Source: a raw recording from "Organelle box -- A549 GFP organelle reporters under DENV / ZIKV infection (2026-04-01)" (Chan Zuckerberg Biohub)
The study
Live A549 human lung adenocarcinoma cells, each well carrying one GFP-tagged organelle marker (SEC61B, TOMM20, EEA1 or CLTA), were imaged in 3D every 6 h on a spinning-disk confocal, uninfected or after dengue or Zika virus was added.

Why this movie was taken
It is one of 17 dengue fields with the TOMM20 marker (wells B3, B4), this one from well B4; 16 Zika and 6 uninfected fields serve for comparison. The collection surveys organelles over time, and no field was chosen for what it shows. Left: GFP-TOMM20 (mitochondrial outer membrane), a maximum projection that may not span the whole cell depth, reduced in size, gamma 0.7, fixed contrast; the brightest parts can saturate. Right: label-free phase, one plane, same field. Scale 0.352 µm per pixel. Only 4 frames, at 0, 6, 12 and 18 h after the first; filming began a few hours after virus addition, exact delay and dose not given. No channel reports which cells are infected. Cells can move, divide or detach unseen between frames. Bleaching, drift and focus are uncorrected. Fields of one well may overlap and are not independent replicates.

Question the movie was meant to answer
Do the mitochondrial network and the cells' shape, number or position change over 18 h in a dengue-exposed well, and if so, how?

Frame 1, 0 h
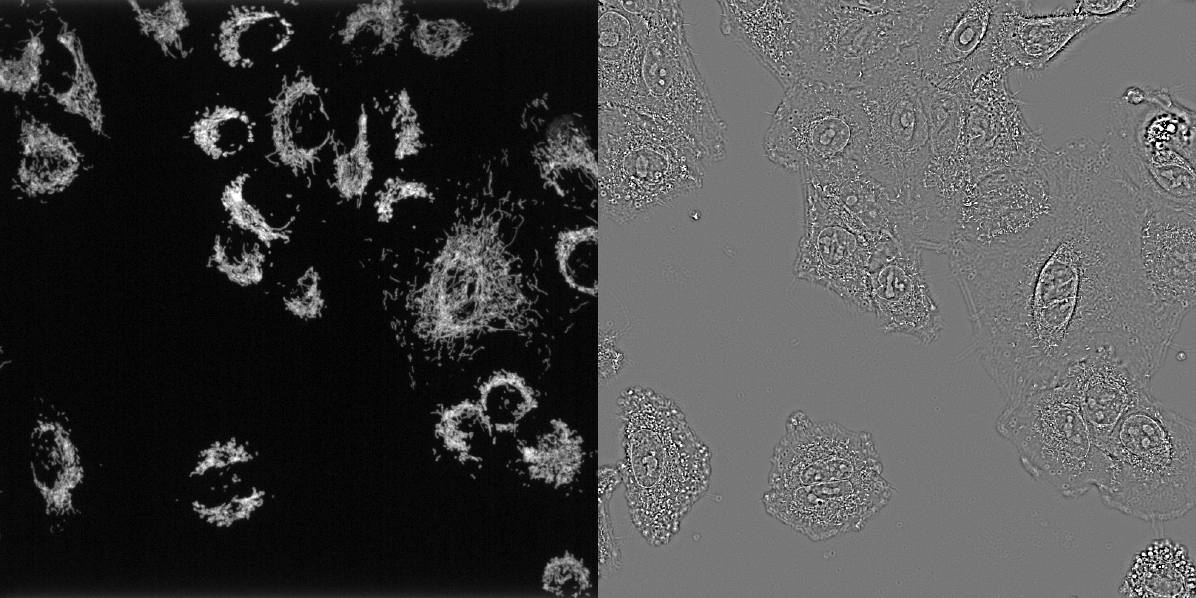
These A549 lung epithelial cells carry GFP on TOMM20, a receptor of the outer-membrane import complex, so the signal outlines mitochondria whether or not they are energised. Mitochondria normally move along microtubules while mitofusins and OPA1 fuse them and DRP1 divides them, so network shape reflects that balance as well as cell spreading. Dengue replicates on ER membranes, which contact mitochondria. In other studies infection has been reported either to elongate mitochondria, which favours replication and dampens early innate signalling [PMC8540793], or to impair fusion, because the viral protease NS2B3 cleaves mitofusins, as shown in A549 cells [PMC4696832]. The series can show whether either change appears here, though not which cells are infected.

A few hours after virus addition, most cells are well attached and flat, in loose islands beside open substrate, with intact nuclei and clear nucleoli. Two cells bordering the open substrate, one isolated and one at the corner, already bear beads or blebs along their margins. Mitochondria mostly crowd around the nucleus as crescents or rings, often on one side, leaving the thin periphery nearly empty. One very large, spread cell instead holds a long filamentous network with scattered outlying pieces. Its elongated nuclear profile is crossed by a bright line, with mitochondria-poor gaps on both sides, so it is probably lobed or two abutting nuclei. Several smaller neighbours hold dense clumps with short rods or dots at the edges. A cell beside the large one bears a dark, vesicle-filled round body, perhaps a dying or engulfed neighbour. Without an earlier frame, this variety is a baseline and cannot be attributed to dengue.

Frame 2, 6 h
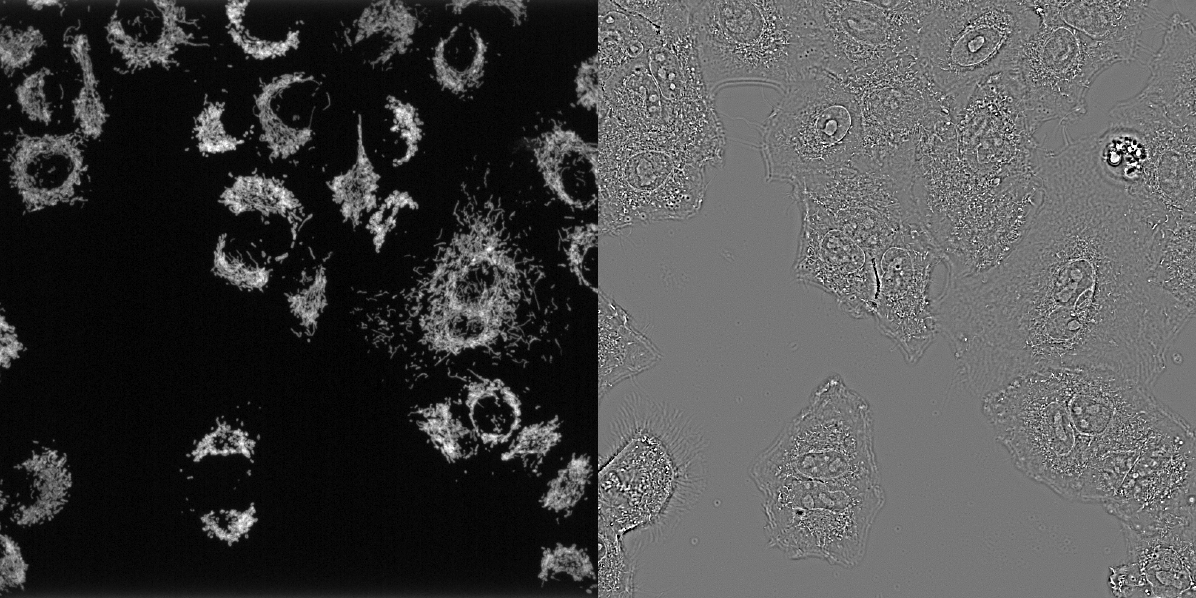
Over these six hours the cells stay attached and spread into free space, with no widespread rounding or loss, so any infection is not yet visibly killing them. Open substrate falls from about a third to a quarter of the field as the upper islands begin to join. The contracted cell at the lower left edge, probably the bead-margined one spread nearby earlier, has left radiating retraction fibres and shows no nuclear outline or nucleoli. A coarse, irregular band lies in their place, with mitochondria in a broad crescent beside it. Condensed chromosomes in mitosis would explain this best, though no DNA label confirms it. Near the lower right island, one flat cell with a round nucleus is replaced by two compact cells meeting at a straight boundary, which fits a completed division or an arrival. The bead-margined corner cell has flattened, so its blebs did not lead to death.

In the very large cell, more mitochondrial pieces now lie outside the dense network, especially toward one side, while many filaments remain. Outward transport with some fission could explain this; general shortening is not clear. The network surrounds two nucleus-sized gaps, and phase shows two nuclear profiles where a transverse line crossed one elongated outline before. The same binucleate or lobed arrangement has probably opened up. One cell cannot implicate dengue, and most neighbours keep their perinuclear crescents and rings.

In the isolated pair of nuclei, the mitochondrial caps have drawn apart, from about 19 to 29 µm between centres, as the cell body lengthens, fitting either sister cells or one binucleate cell. The vesicle-filled body is now compact and lacks clear TOMM20 signal, favouring a dead-cell remnant.

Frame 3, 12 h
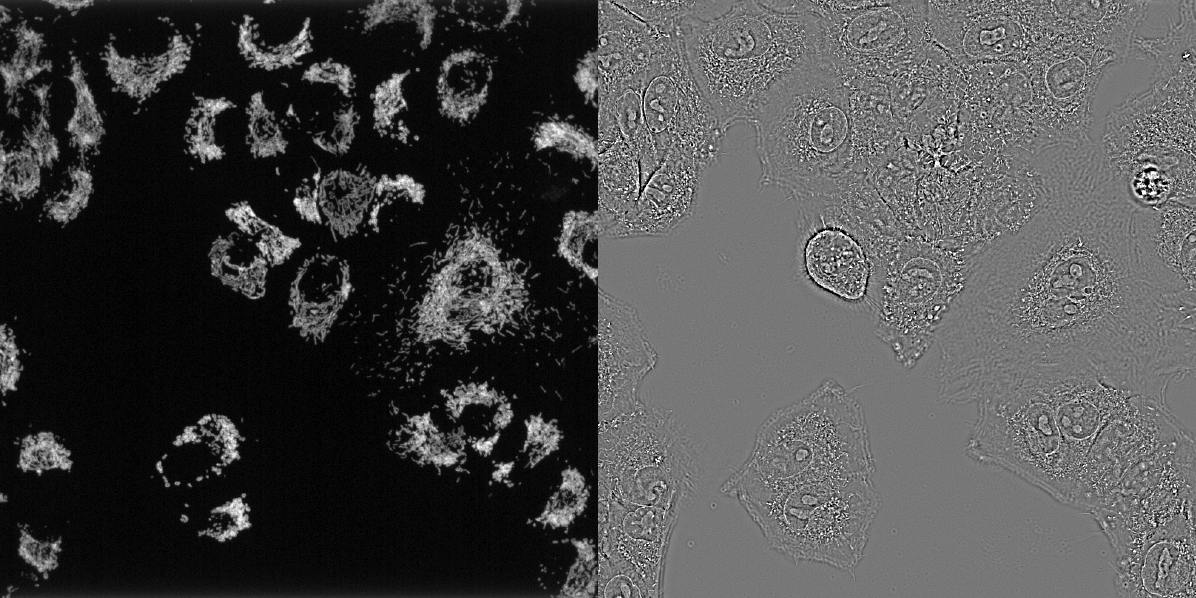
The cells keep rearranging and dividing, and cell loss is not evident. At the lower left edge, the contracted cell that lacked a nuclear outline gives way to two flat cells. Their nuclei are pressed together, with irregular nucleoli and mitochondrial caps on opposite outer sides, as expected of sister cells that have rebuilt their nuclei. The flat cell that lay below it earlier still seems to be there, as a third cell. Completed mitosis is therefore the best reading, though cytokinesis itself fell between frames and an arrival is not strictly excluded.

One cell at the central island's edge has rounded up sharply. Phase shows coarse granules but no clear nuclear outline, and mitochondria remain as looped tubules around a dark centre, which argues against advanced death. Mitotic rounding fits best; loosening attachment or dengue injury is not excluded.

In the very large cell, fragmentation is now clear. Short rods and dots are scattered far from a still dense perinuclear network, with roughly twice as many pieces lying well outside it as six hours before, and fewer are long. Fission with outward transport is likely. A strip of mitochondria still runs between two nuclear territories, each with its own nucleolus, so the binucleate or deeply lobed reading holds although the outlines now lie closer. The upper isolated nucleus gains a ring of bead-like mitochondria, and a central-island cell holds rounded dots, suggesting local fission or swelling. Nearby cells keep tubules, so the change is not field-wide.

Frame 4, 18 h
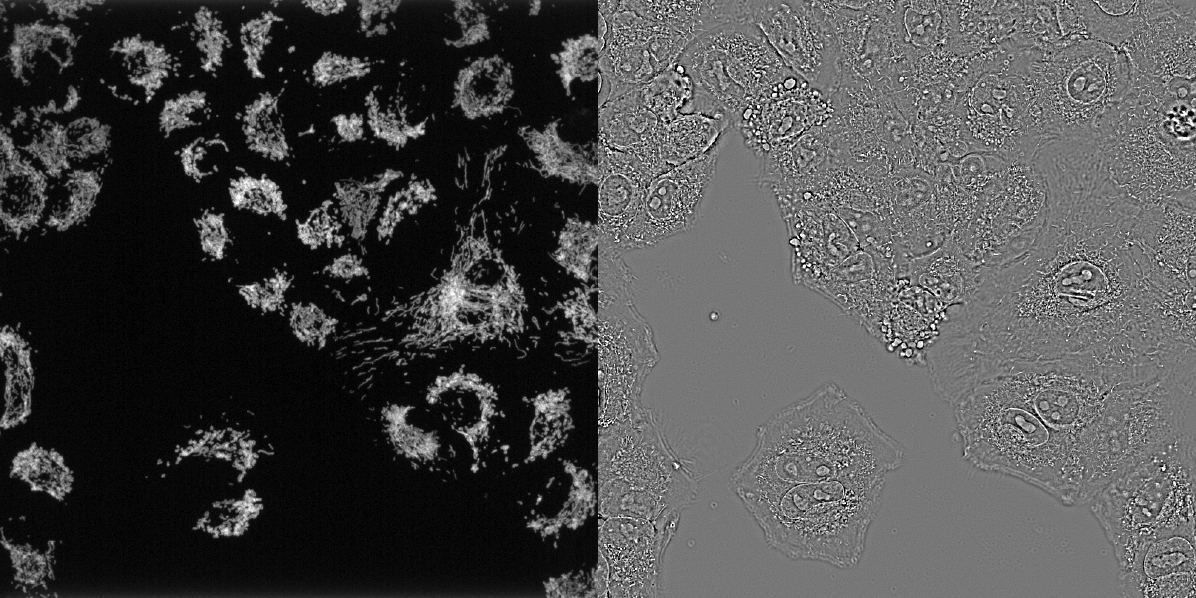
The very large cell rebuilds its mitochondrial network. Scattered short rods give way to long filaments in near-parallel tracks toward two edges, converging on a dense perinuclear hub. Far-lying pieces fall by about two fifths, and pieces longer than 4 µm now make up about two thirds of the peripheral length, against about a third at 12 h. Renewed fusion and extension along microtubules is likely, so the earlier fragmentation was reversible rather than steady damage. Dengue-driven elongation is possible, but one cell cannot show it, and most neighbours keep compact clumps of short rods or dots beside a cell that remains tubular.

The rounded cell is gone. In its place, two flattened nuclei lie side by side across a fine boundary, with compact mitochondrial clusters on their outer sides. This resembles the earlier pair at the lower left edge and makes completed mitosis the best reading, although detachment with neighbours moving in is not excluded. The isolated pair's nuclei are pressed together again, as at the start, and the bead-like ring has loosened into a crescent.

A cell at the island's tip is crowded with vesicles or blebs, another at the island's upper edge is similarly beaded, and smaller blebs line the free edge beside the probable sister cells. Similar blebs were present at 0 h on a cell that later flattened, so they need not mean injury; re-spreading or stress are both possible, and TOMM20-labelled mitochondria remain. In the crowded upper-left island, one cell has drawn in to a sharply outlined shape. Widespread cell loss is still absent.

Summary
TOMM20 marks the outer membrane of mitochondria, whose layout depends on fusion, fission, microtubule transport and cell spreading. At 0 h these A549 cells are mostly flat, with mitochondria crowded beside or around the nucleus. One very large cell instead carries an extensive filamentous network around a nucleus that appears double or deeply lobed throughout. By 6 h somewhat more pieces lie outside this network, and at 12 h many short rods are scattered far into the periphery. At 18 h long, aligned filaments converge on a dense perinuclear hub, so the network was remodelled rather than progressively lost.

The other cells rearrange and fill space: open substrate falls from about 33 to 20% of the field, and mitochondrial clusters increase from roughly 25 to 40. This fits division plus immigration, though clusters are not an exact cell count. An edge cell contracted at 6 h, with a coarse band in place of its nucleus, is replaced at 12 h by two flat cells with apposed nuclei. A central-island cell rounds at 12 h, and two apposed nuclei occupy its place at 18 h. Mitosis probably explains both, but no DNA label or cytokinesis confirms it. Several cells have blebbed margins at 18 h, as two did at 0 h, without widespread death.

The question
The movie answers it partly. Cell positions and shapes clearly change across all four frames, and the field becomes more crowded, with no net loss. Mitochondrial change is clearest in the very large cell, which moves from long filaments (0 and largely 6 h) to many scattered short rods (12 h) and on to long tracks (18 h). Many neighbours hold compact clumps of short rods or dots at 18 h, but some did so at 0 h, and tubular cells persist, so no uniform field-wide shift is shown. The movie cannot attribute any change to dengue: infection is unmarked and no frame precedes virus addition. One uninfected field from the same collection also becomes crowded (about 28 to 42 clusters), contains a large spread cell whose filaments partly break up and rearrange, and has blebbed cells at 0 h that flatten by 6 h. None of these behaviours therefore requires infection, but one control field cannot exclude a subtler effect.

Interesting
1. The very large cell scatters its mitochondria and later aligns them. This could reflect reversible fission with outward transport, or cytoskeletal reorganisation in a binucleate, polyploid or senescent cell. The sequence is clear, the cause unknown; a similar large cell remodels its network in an uninfected field. Minute-scale imaging with microtubule and DNA labels, plus dengue NS3 staining, would test it.

2. The isolated pair of nuclei stays together for 18 h, with mitochondria mainly on their outer sides. The nuclei abut, part and abut again. Binucleation after failed cytokinesis, or sister cells that remain attached, could explain it. The persistence is fairly certain, the interpretation is not. A membrane label would distinguish them, and counts in uninfected wells would show whether such pairs are unusual.

3. A vesicle-filled body near the large cell persists from 0 to 18 h, becoming compact and shifting position with neighbouring cells. An A549 cell may have engulfed a dead neighbour and be digesting it slowly. I am moderately confident it is a remnant, less so that it is inside a cell. Three-dimensional membrane imaging with LAMP1 or an acidity probe would test this, and viral antigen staining would show whether infected material is taken up.

